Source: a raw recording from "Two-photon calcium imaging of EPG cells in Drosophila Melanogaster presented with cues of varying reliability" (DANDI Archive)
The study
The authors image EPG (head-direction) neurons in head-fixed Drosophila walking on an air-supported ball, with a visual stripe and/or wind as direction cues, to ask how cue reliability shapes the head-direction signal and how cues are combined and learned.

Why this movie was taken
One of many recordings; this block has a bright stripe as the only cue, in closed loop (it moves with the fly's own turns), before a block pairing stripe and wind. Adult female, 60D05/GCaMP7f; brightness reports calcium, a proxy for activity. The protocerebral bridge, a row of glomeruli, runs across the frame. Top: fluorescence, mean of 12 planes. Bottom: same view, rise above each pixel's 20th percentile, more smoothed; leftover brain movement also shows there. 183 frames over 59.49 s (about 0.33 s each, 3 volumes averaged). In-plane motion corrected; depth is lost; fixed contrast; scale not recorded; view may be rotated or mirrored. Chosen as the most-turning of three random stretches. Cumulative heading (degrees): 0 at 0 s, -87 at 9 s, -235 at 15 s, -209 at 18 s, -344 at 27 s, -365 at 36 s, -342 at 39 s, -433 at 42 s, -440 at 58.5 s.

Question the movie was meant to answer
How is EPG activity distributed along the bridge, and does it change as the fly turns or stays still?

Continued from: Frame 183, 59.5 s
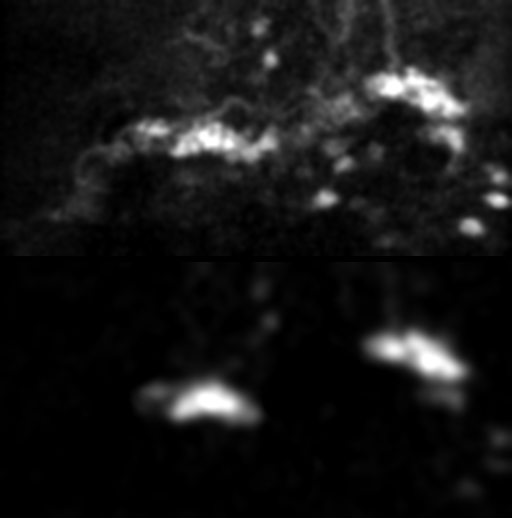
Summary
EPG neurons hold the fly's heading as one bump of activity on the ellipsoid-body ring, which appears as two copies along the protocerebral bridge. From other work, recurrent excitation and broad inhibition maintain the bump, turning inputs (PEN) shift it (PMC5440168) and visual ring neurons anchor it.

From 0 to 12.4 s both copies moved the same way by about four glomeruli, overshooting the first turn and slipping back slightly by 7.8 s. At 13.1–14.1 s they jumped across the seam, each re-entering at the other end of its half, during the turn to -235 degrees. Trailing activity took until 18.6 s to clear. The bump then drifted slowly during the next turn (to 26.8 s), weakened and spread until about 32.7 s while the fly hardly turned, and was compact again by 33.3 s. After a slight reversal by 38.9 s, matching a small turn back, it advanced between two and three glomeruli by 43.1 s as the fly turned to -433 degrees. It gained about half a glomerulus more by 45.8 s, then held its place to 59.5 s and became stronger after 51 s.

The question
EPG activity formed two compact groups, one in each half, separated by near-silent glomeruli (12.4, 18.6 and 59.5 s). Both groups moved together during turns and wrapped once. At 41.8 s old and new peaks were active together mid-handover. With little net turning, from about 46 to 59.5 s, both stayed on the same glomeruli.

The bump moved about 510 degrees in total for 440 degrees of turning, using 45 degrees per glomerulus. Similar headings gave similar patterns: the starting pattern returned at 33 to 37 s, after one full turn, and the pattern of 6 to 9 s (about -80 degrees) returned after 43 s (about -430 degrees). So the movie answers the question well, with limits: heading is sampled every 1.5 s, the conversion to angle is approximate, and walking is not shown, so low net turning need not mean a still fly. It cannot separate the stripe's contribution from that of self-motion.

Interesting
1. The bump ran ahead, then fell back into register. By 18.6 s it had moved about 310 degrees although heading was about -210 degrees, and the lead shrank to less than half a glomerulus by 34.3 s. Uneven glomeruli cannot explain it all: at 13.5 and 18 s the headings were similar (-198 and -209 degrees) but the bump differed by more than 80 degrees. A temporary error later corrected by the stripe is possible. Confidence: moderate. Test: plot bump phase against frame-by-frame heading, with the stripe on and off.

2. Activity lingered at the seam. The old outermost glomerulus took about 3.5 s after its peak to lose half its signal, against about half a second for EPGs behind the bump in the same crossing. It may be the trailing flank of a broad bump spanning the seam, or neighbouring headings may have competed before one won. Confidence: high for lasting activity, low for the mechanism. Test: look for the same slow clearing away from the seam and in the ellipsoid body, using a faster indicator.

3. Bump strength changed with little shift, weakening and spreading near 30 s and rising from 51 s to the end. From other work, bump amplitude rises with turning speed, partly through dopamine (PMC9729112), and in two other recordings of this dataset EPG activity was weaker when heading did not change. That could explain the weakening near 30 s, but not the strength kept at the end with hardly any turning. Arousal, forward walking or inhibition might set compass strength separately. Confidence: low to moderate, because depth movement could contribute. Test: record walking and a calcium-insensitive reference fluorophore, then manipulate the inhibitory Δ7 neurons.

